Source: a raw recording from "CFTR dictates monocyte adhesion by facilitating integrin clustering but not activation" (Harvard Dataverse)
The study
The authors ask how CFTR, the channel mutated in cystic fibrosis, affects monocyte adhesion and the integrins involved. Flow-chamber recordings were made on three days, with or without the chemokine CCL2 and with 0, 10 or 50 µM CFTR inhibitor.

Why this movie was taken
It is one field of many in that collection, from 15 September 2022: 10 µM CFTR inhibitor (compound and timing not recorded), no CCL2 (inferred from the folder label). The monocytes' source is not recorded for this assay; other folders use human blood monocytes. The paper describes a chamber coated with P-selectin and ICAM-1. 'Rolling' in the file name is the assay, not a description of each cell. The image is transmitted light with DIC-like relief; nothing is fluorescent and integrins are not labelled, so their clustering and activation cannot be seen. Dark bands at top and bottom appear to be channel walls. Flow is inferred to run right to left; shear stress and time since flow began are unknown. Single panel, 512 x 512 px, about 0.97 µm per pixel (inferred); 200 frames, 0.3 s apart, 0 to 59.7 s. Every third raw frame is shown, with fixed contrast and no registration or shading correction.

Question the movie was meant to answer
How do monocytes treated with this inhibitor dose, without CCL2, behave on the coated surface under flow?

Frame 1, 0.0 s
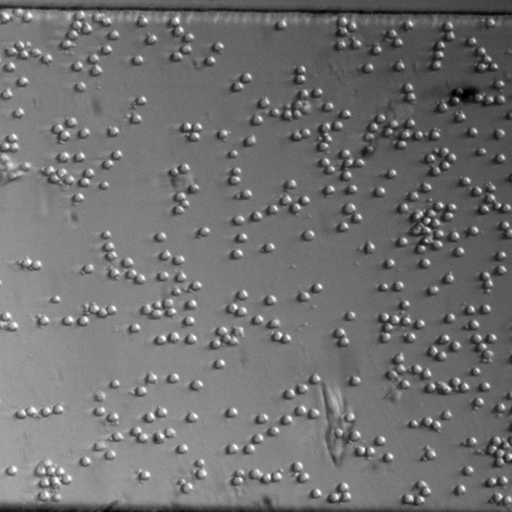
Monocytes here meet a simplified vessel wall: a flow chamber reportedly coated with P-selectin and ICAM-1. In other work, PSGL-1 on the tips of leukocyte microvilli forms short-lived bonds with P-selectin, so cells tether and roll as bonds form in front and break behind. Chemokine signalling then switches β2 integrins such as LFA-1 to a high-affinity state that grips ICAM-1 and stops the cell; α4β1 also serves monocytes, but its usual partner VCAM-1 is not listed in this coating. CCL2 is absent, so any firm hold would have to come from basal integrin activity, signalling through PSGL-1, or dense selectin bonds. The inhibitor tests whether blocking CFTR, an anion channel, alters that behaviour, though one movie without its control cannot answer this.

Several hundred cells already lie in one focal plane near the surface, so accumulation probably began before recording. Nearly all are round and about 10–12 µm across, with no obvious spreading or crawling shape. Many sit in short strings and clusters, which could reflect capture of passing cells by bound ones, or simply settling. Small bodies beside some cells may be platelets or blebs. A single frame cannot separate rolling from arrest; displacement over the next seconds will.

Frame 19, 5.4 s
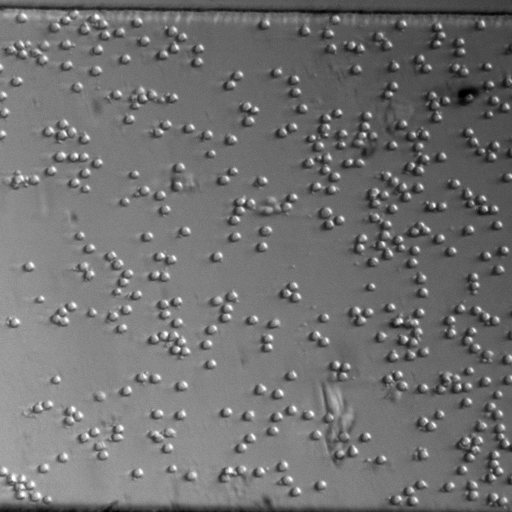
Most of the monocytes are rolling slowly, not arrested. Individual cells stay round and move right to left, confirming the inferred flow direction, at mostly about 1–4 µm/s, while a few faster ones reach 7–8 µm/s. Blurred cells and groups appear briefly, probably moving faster or farther from the surface. The slow, sustained travel near them fits bond-limited rolling, likely through PSGL-1 and P-selectin, though neither is visible and the shear is unknown. Differences in speed between neighbours probably reflect how many bonds each cell holds.

About twenty cells, some 8% of those that can be followed, stay put; many are round and others irregular or pale. They may be firmly adherent, snagged or damaged. One blurred trio resolves into sharp cells within a second, which looks like fresh tethering beside cells already rolling. The dense cluster loosens and its members rearrange, so it is a changing crowd of rollers more than a fixed aggregate. Without CCL2, sparse arrest is expected, so it cannot be credited to the inhibitor.

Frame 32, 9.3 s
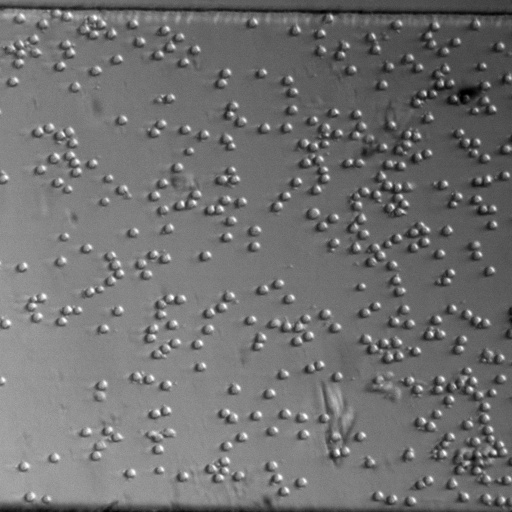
Two modes of travel are now clear. Single monocytes keep rolling at roughly 1–3 µm/s, but loose groups sweep past them at about 20 µm/s or more, faster than the upper range I gave earlier. A group probably moves faster because its members stick farther into the flow and take extra drag while only some are bonded to the surface.

One such group, in the downstream part of the crowded region, overtakes slow rollers and shifts and strings out as it goes. Two cells trailing it then creep at ordinary rolling speed, so groups seem able to hand cells to the surface. In other leukocytes, cell-to-cell capture uses L-selectin and PSGL-1, and platelets can bridge cells; neither can be identified here. Collision could also do it.

Another group leaves through the downstream edge within a second, while a fresh, partly blurred one arrives upstream. A few irregular cells with small attached bodies still hardly move, but rollers show no general conversion to arrest.

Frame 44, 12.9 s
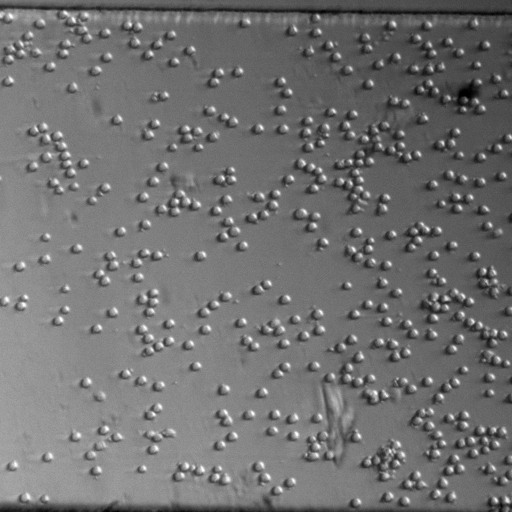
Small clusters let go of the surface, hop and are caught again, which extends the hand-off I suggested earlier. Just upstream of the fibre-like object, a cluster that had been creeping in focus moments before blurs at the start of this interval, and within about 0.6 s it is sharp again some 25 µm downstream as four or five round monocytes. It then creeps at roughly 3–6 µm/s and loosens by the end. Probably several members lost and then regained surface bonds almost together, sharing the drag.

A larger compact group enters upstream, slows, then moves on and opens into a looser string. Cells bonded to the surface would lag while exposed ones are carried forward, pulling it apart; its cell–cell contacts are therefore probably weak. The big lower group still averages about 24 µm/s, but in surges and pauses, and ends rounder, so not all groups disperse.

Most single cells keep rolling slowly. One round trio near mid-channel barely moves, so stationary cells are not all misshapen; whether integrins or dense selectin bonds hold them is unknown.

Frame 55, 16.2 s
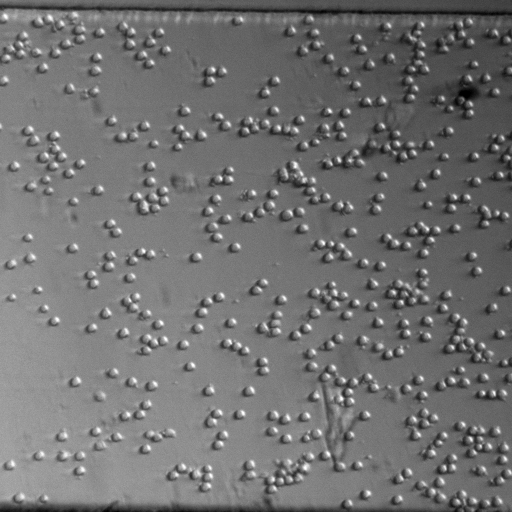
Large groups move in jumps and holds, as expected when a few bonded members anchor a bulky mass until their bonds fail; in neutrophils on P-selectin, breaking a single load-bearing tether makes a cell jump forward (PMC4928115). The big lower group barely shifts at first, jumps roughly 40 µm within 0.6 s, flattens into a row along the channel, pauses for about a second, then jumps again at the end. It appears to leave one or two cells behind, so the rounding I noted earlier was temporary.

The pause comes just below the tip of a fixed, fibre-like object, but that object need not be what holds the group. Of a cluster of about four that meets the fibre's upstream side, one cell crosses it within about 2 s and its companions slow to ordinary rolling. The fibre probably lies largely out of the cells' path and mainly distorts their outlines.

The crowd higher up, near the upstream side, is also replaced. One group blurs, strings out and travels about 100 µm downstream, while another arrives, mixes with slower cells and occupies nearly the same place. A lasting crowd is therefore not evidence of arrest. Most single monocytes still roll at about 1–3 µm/s, stay round and show no general stopping.

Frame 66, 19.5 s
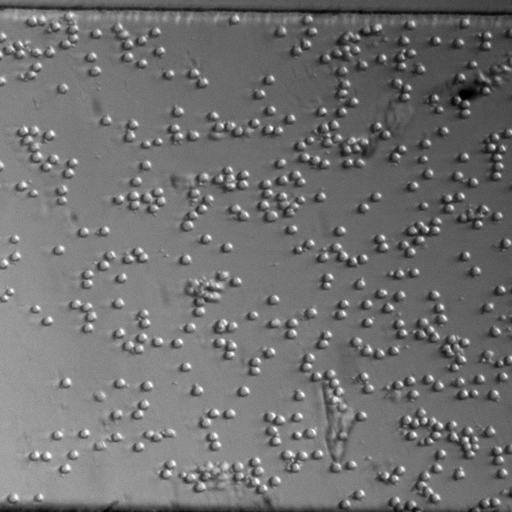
Weakly held rollers can be swept up as well as delivered by passing groups, which adds the reverse of the hand-off I described earlier. In the mid-lower channel, a compact group spreads out and runs into a loose patch of rolling monocytes just downstream. A denser clump then emerges and travels about 100 µm in 1.5 s (about 65 µm/s), leaving scattered cells where the patch had been. Individual cells mix too much to trace, but the clump probably carries some of the patch with it. Collision and added drag would overload the few short-lived bonds holding each roller, as expected if these are P-selectin bonds without firm integrin backing.

The big lower group creeps at about 15 µm/s, then surges at the end, blurring as it catches the slower cells ahead. Away from these encounters, single cells still roll at about 2–4 µm/s, while a handful downstream in the lower half remain fixed. Local cell counts therefore depend on collisions as well as on each cell's adhesion.

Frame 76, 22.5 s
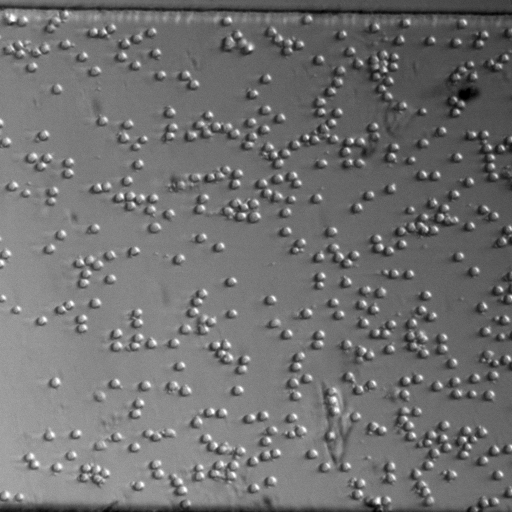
Two crowds come apart, probably because their members are held by different numbers of surface bonds. The big lower group splits within about 0.6 s. A compact clump of roughly half a dozen monocytes goes ahead at about 40 µm/s, slows to nearer 10 µm/s by 21.0 s, then hops about 30 µm between 21.6 and 21.9 s, dropping a cell, and almost stops again. Others trail as scattered slow rollers. This group therefore also disperses, contrary to my earlier example of one that might not, and its hop suggests that a few last anchors gave way and new ones formed within a fraction of a second.

The mid-channel clump fails differently: it holds until about 20.4 s, blurs and stretches, then is gone by 21.0 s, leaving a few cells that keep rolling. It probably lost its last anchors and lifted into faster fluid, though departure from focus cannot be told from exit downstream.

Cells overlapping the fibre look altered but keep advancing at about 1–5 µm/s, the pace of rollers elsewhere, so it is not arresting them. Elsewhere, single cells keep rolling, with no general stopping.

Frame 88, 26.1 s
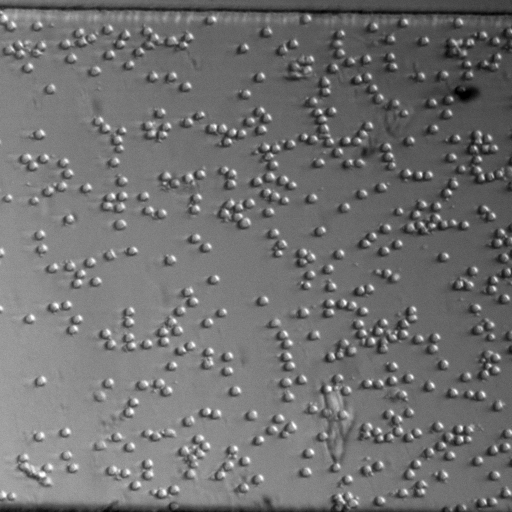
The monocytes keep cycling between firmer and weaker surface holds, including those passing the fibre-like object. A stack of about three cells overlapping it creeps at only about 1–2 µm/s until 24.3 s, within the usual range for rollers, then breaks up within 0.6 s. An irregular cell hops about 10 µm, lies just downstream and then creeps at only a few µm/s, while others keep moving across. Because the stack was advancing all along, slow rolling with a small bond failure explains it without trapping. Newly arriving cells may have nudged it.

The leading lower clump holds for about a second, then moves roughly 60 µm by the end, as if a few anchoring bonds had failed. It stays compact, so its contacts outlast its grip on the surface. By contrast, a tight group near the upper wall opens into a row of slower cells, and a small mid-lower cluster surges into the rollers just downstream.

Most singles still roll at about 1–4 µm/s, and the few fixed cells stay put. There is no sign of arrest spreading.

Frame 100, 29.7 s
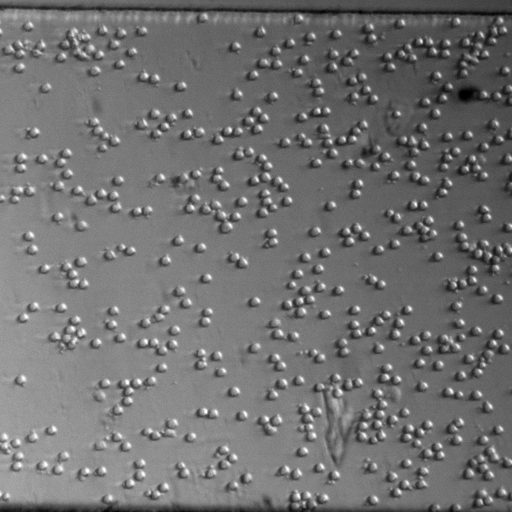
Whole clumps now seem to lose all surface bonds, travel briefly with the fluid, and be caught again. A compact clump of about seven monocytes gathers at the downstream edge of the crowd above the fibre by 28.5 s and is still there at 28.8 s. At 29.1 s a blurred group lies about 100 µm downstream, and by 29.4 s a similar clump sits another 160 µm on, where it stays and sharpens. If these are the same cells, they averaged about 430 µm/s, some two hundredfold faster than neighbouring rollers. Such speed suggests near-free transport, so the slow rolling really is the braking work of adhesion bonds.

Likewise, a lower cluster apparently jumps about 120 µm between 26.7 and 27.3 s, most of it within the first 0.3 s, then creeps and loosens. Such recapture without CCL2 fits ready-made selectin binding.

Two cells overlapping the fibre hop clear of it and join others just downstream, while another pile builds upstream. Most singles still roll at about 2 µm/s, while the few fixed cells hold.

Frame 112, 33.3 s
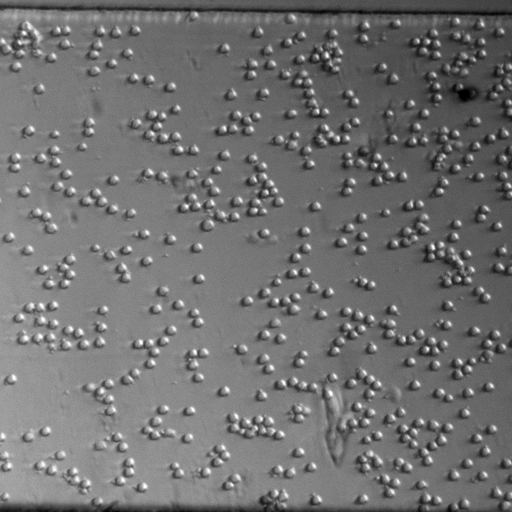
The monocytes are now gathering and dispersing through collisions, while the surface keeps setting their pace. The pile upstream of the fibre thins within 0.6 s to a short string. Some of its cells probably slipped past and knocked on the column just downstream, which breaks up. Several cells then join slower ones ahead, making a loose raft of about nine. Here, rollers act as moving obstacles, so crowding needs no strong cell–cell adhesion.

Braking repeats near the lower wall: a blurred group comes into focus as it slows from roughly 40 to 7 µm/s between 31.5 and 33.3 s, probably as new surface bonds share the drag. By contrast, a compact clump near the upper wall still runs at about 55 µm/s, and the dense lower downstream cluster opens into rows of slow rollers, with some newcomers probably mixed in.

Most singles still roll at about 2–3 µm/s. A few round or irregular cells hold throughout, with no visible spread of arrest.

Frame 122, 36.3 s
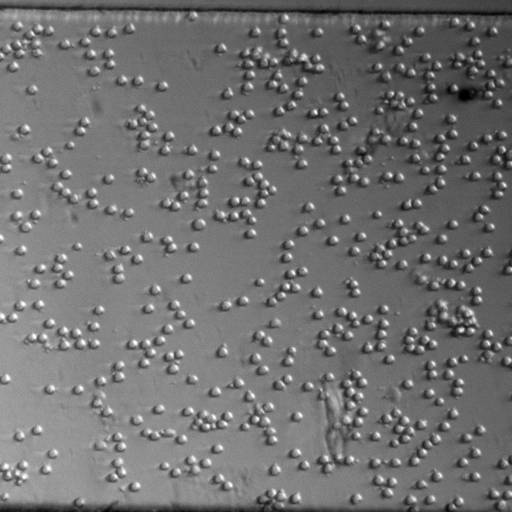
A landing clump is held by its best-anchored members, while the rest are carried ahead. Upstream, just above mid-channel, a crowd of monocytes splits within 0.6 s. Its front part jumps roughly 30 µm, then slows to about 8 µm/s, while the rear part stays and opens into a row along the flow. A compact clump near the upper wall also unrolls into a row of slow rollers. Cell–cell contacts therefore often yield before all surface bonds do.

A clump carried at about 18 µm/s reaches the lower tip of the fibre by 34.8 s, slows and opens into a row along the flow whose members creep on across the tip at only a few µm/s. New surface bonds would explain this braking; contact with the fibre may have helped, but it does not hold the cells. The group near the lower wall, which was probably the one being braked earlier, now barely moves, while a single cell rolls up to it at about 6 µm/s. Weaker flow or contact at the sidewall could explain this without integrin arrest.

A large clump enters upstream, pauses, then surges at about 30 µm/s. Most singles keep rolling at about 1–4 µm/s.

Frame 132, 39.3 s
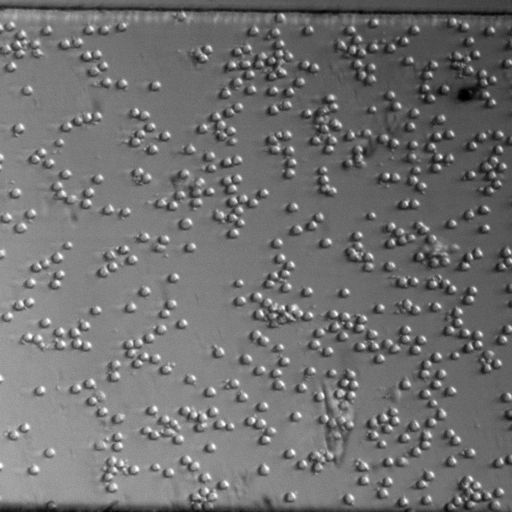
The bulky clumps now show directly why they outrun single monocytes: they are stacked, with some cells riding above those touching the surface. The large upstream clump creeps until about 37.2 s, runs at roughly 70–80 µm/s into a patch of slow rollers, and brakes by 38.4 s. At 38.7 s out-of-focus cells lie over sharp ones. By 39.3 s a compact group of about ten is well ahead, while a row of rollers, probably both residents and shed members, remains behind. The upper layer probably felt faster flow and had no surface bonds of its own.

The clump near the lower wall holds until about 38.7 s, then apparently jumps some 65 µm within 0.6 s, so its earlier near-stop was temporary, not durable arrest. The single cell beside it keeps rolling slowly.

At the fibre, cells crowd round the lower tip and edge past at a few µm/s. Elsewhere most singles still roll at about 2–4 µm/s, and a few cells stay fixed.

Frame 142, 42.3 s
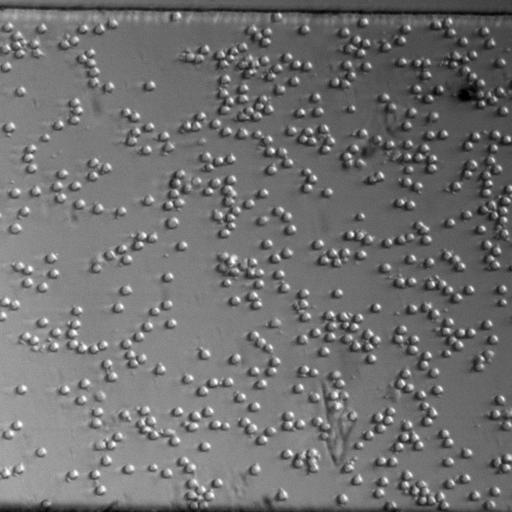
Collision with slow rollers now brakes a fast clump, and the residents are left bound to the surface rather than swept away. The out-of-focus monocytes entering upstream around mid-channel cover roughly 95 µm in 0.6 s (about 160 µm/s), hit a small rolling cluster and slow to nearer 30 µm/s, blurring and sharpening as they pass. A row of about seven cells stays behind at rolling speed, while a stacked clump goes on. The residents probably gave it physical resistance, and contact may also have brought some newcomers down to where surface bonds could form.

Above it, one cluster splits: its leading part advances at about 22 µm/s, the rest at roughly 7 µm/s, again suggesting unequal anchoring. The compact group noted well ahead at 39.3 s is gone by 39.9 s, leaving a few rollers; it probably detached.

Cells that overlapped the fibre have rolled on across it. Most singles still roll at about 2–4 µm/s, and arrest has not spread.

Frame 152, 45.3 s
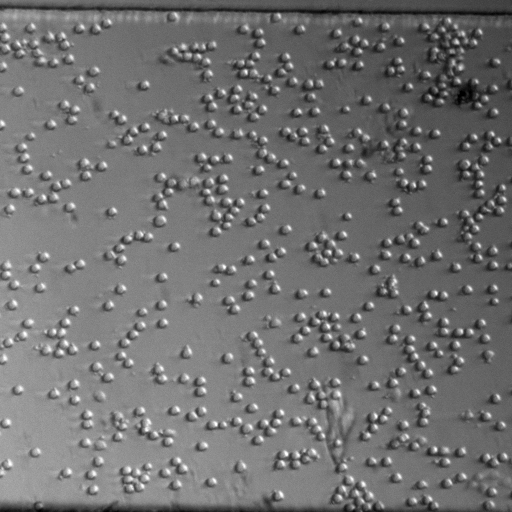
Three separate clumps release their surface hold within about a second of each other, then are caught again. Two lie against the lower wall: each creeps until about 43.2 s, moves some 50-60 µm by 44.4 s, and nearly stops. An irregular group with small attached bodies, upstream above the fibre, surges at roughly 40 µm/s, compacts and brakes to under 10 µm/s. Their timing could be chance bond failure or a brief rise in flow. Nearby single monocytes show no obvious matching surge, but in other work selectin rolling is buffered against changes in shear, so a pulse is not excluded.

The stacked clump in mid-channel meets a different end: its out-of-focus part pulls away at about 60 µm/s and is gone by 43.8 s, leaving scattered rollers. Near the upper wall, a crowd of about twenty arrives within 0.6 s, already in focus.

Singles still roll at about 1–4 µm/s; the few fixed cells hold.

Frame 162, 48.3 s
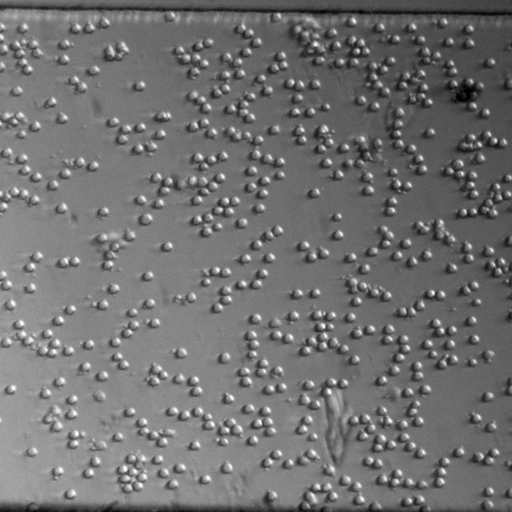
Bond number and stacking, more than clump size, seem to set how fast these monocytes travel, which refines my earlier link between bulk and speed. A flat, sharply focused clump near the lower wall, downstream of the fibre, packs from about eight to ten cells yet advances at only about 1-2 µm/s. Probably most members touch the surface and share the load, though slower flow beside the wall may help.

By contrast, only four or five cells near the upper wall run ahead of a slower group, jump roughly 40 µm, nearly hold until 48.0 s, then jump again. The upper-wall crowd splits by 46.8 s: its partly out-of-focus front runs on at about 50 µm/s while the rear loosens into slow rollers. Likewise, most of the mid-channel group vanishes after 47.7 s, leaving about three rollers.

The irregular group above the fibre unrolls into a row, and the pile at the fibre's tip thins as newcomers collect upstream. Singles still roll at about 2-3 µm/s, without spreading arrest.

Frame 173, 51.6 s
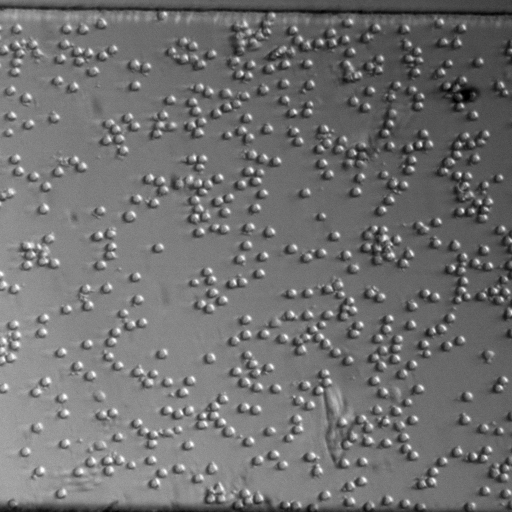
Even a flat, well-spread clump of monocytes can let go abruptly, so sharing load across surface bonds delays release without preventing it. The packed group near the lower wall barely advances until 51.3 s. By 51.6 s nearly the whole packed part has gone, with blurred streaks just downstream where its cells are being carried off, while a short row along its edge stays behind. Its slow creep, which I linked to bond sharing in my last note, was therefore a temporary hold. Loss of a few key bonds may have overloaded the rest almost at once.

Another lower-wall group shows the opposite: it covers about 75 µm between 48.9 and 49.5 s, over 100 µm/s, then slows as a row, to under 10 µm/s by the end, consistent with progressive bond formation.

Near mid-channel upstream, an arriving clump runs into slow rollers, sheds a column of about six cells and continues with probable residents mixed in, slowing from about 80 to 40 µm/s. Most singles still roll at about 2–4 µm/s; the few fixed cells hold, and arrest has not spread.

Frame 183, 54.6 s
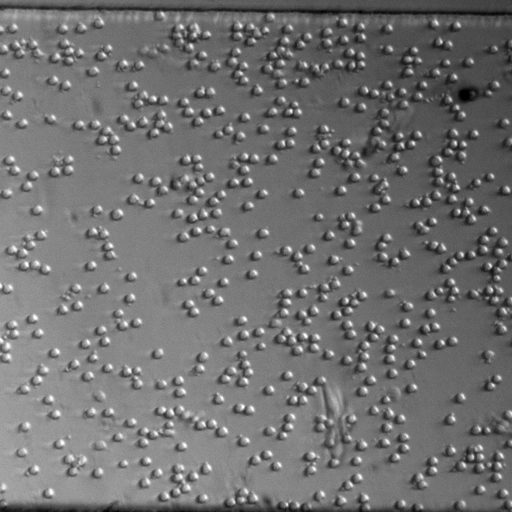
Stacked monocytes shed their surface-bound members when a clump breaks loose. Upstream of mid-channel, about fifteen partly overlapping cells split by 52.2 s: most run about 60 µm downstream, roughly 100 µm/s, while about five stay as slow rollers. The travelling mass slows briefly, surges again, and is largely gone by 54.0 s, leaving a few cells. Uneven bonding would explain this, with cells touching the surface held back while those above take the drag.

Just behind it, a blurred group sharpens into four or five cells and then moves at only about 6 µm/s, probably a fresh landing. The cells blurring away near the lower wall in my last note were recaptured within 0.3 s: a sharp clump of about nine appears some 75 µm downstream of the old site at 51.9 s, holds through 52.5 s, and is gone by 53.1 s. They probably stayed together, so cell–cell contacts outlasted the surface bonds.

More cells now overlap the fibre, but they are on the move: one small group advances about 15 µm across it between 53.1 and 54.3 s. Most singles still roll at about 1–3 µm/s, and arrest has not spread.

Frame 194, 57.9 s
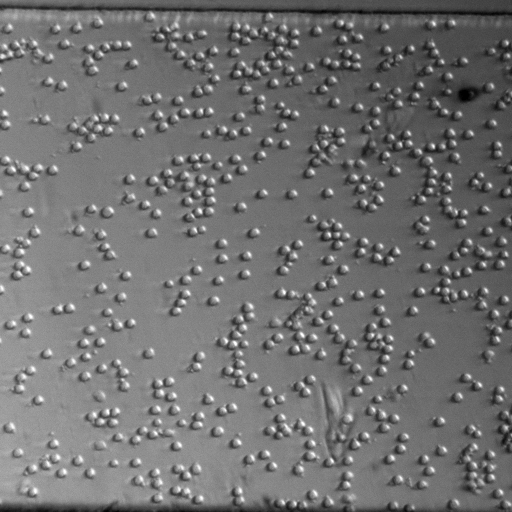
Slow rollers are replaced within seconds when a passing group breaks their hold and the next group takes their place, so a patch can look occupied without any cell being arrested there. Upstream of the fibre, just above its top end, a blurred group reaches three or four slow monocytes at 55.2 s. By 55.8 s they are gone, and a column about 40 µm downstream has filled in. Probably residents and newcomers moved there together, at roughly 65 µm/s. Another blurred group arrives at 57.3 s and sharpens into a compact cluster almost where the first cells sat. The column meanwhile bunches and partly overlaps by 57.9 s, probably stacking as upper cells lose surface contact.

Higher up, a flat clump of about seven persists at only about 4 µm/s. The small group crossing the fibre is clear of its downstream side by 54.9 s, so the fibre is not holding it.

Most singles still roll at about 2–3 µm/s, and a few stay fixed. Rolling without spreading arrest suits weak basal integrin engagement without CCL2; any CFTR effect needs the matched controls.

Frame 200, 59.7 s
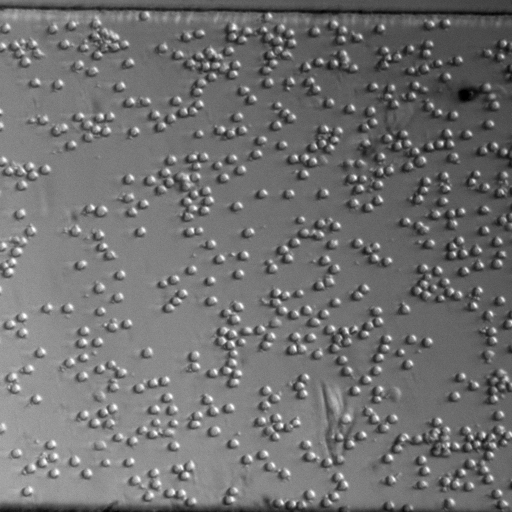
A deep stack of monocytes is being brought down to the surface and flattened, probably because its lower cells bond while those above are still carried forward. The clump, at least twenty cells, enters upstream in the lower part of the channel at roughly 130 µm/s, meets slow rollers and brakes by 58.8 s. Its out-of-focus upper cells then run ahead, and by 59.7 s it forms a mostly sharp row about 100 µm long, probably with residents mixed in. Near the upper wall, another group moves about 60 µm into a row of rollers and stops by 59.4 s, still stacked. The column above the fibre instead opens into a single layer, so its overlap was brief.

Beside the fibre, a pale, round, fixed body shows more clearly as a roller moves off it. It had the same outline and size earlier, so it is not swelling; a flattened or dying cell, or cell remains, would look like this.

Most singles still roll at about 2–4 µm/s. Over this minute, rolling, release and recapture dominate; whether CFTR inhibition contributes cannot be judged here.

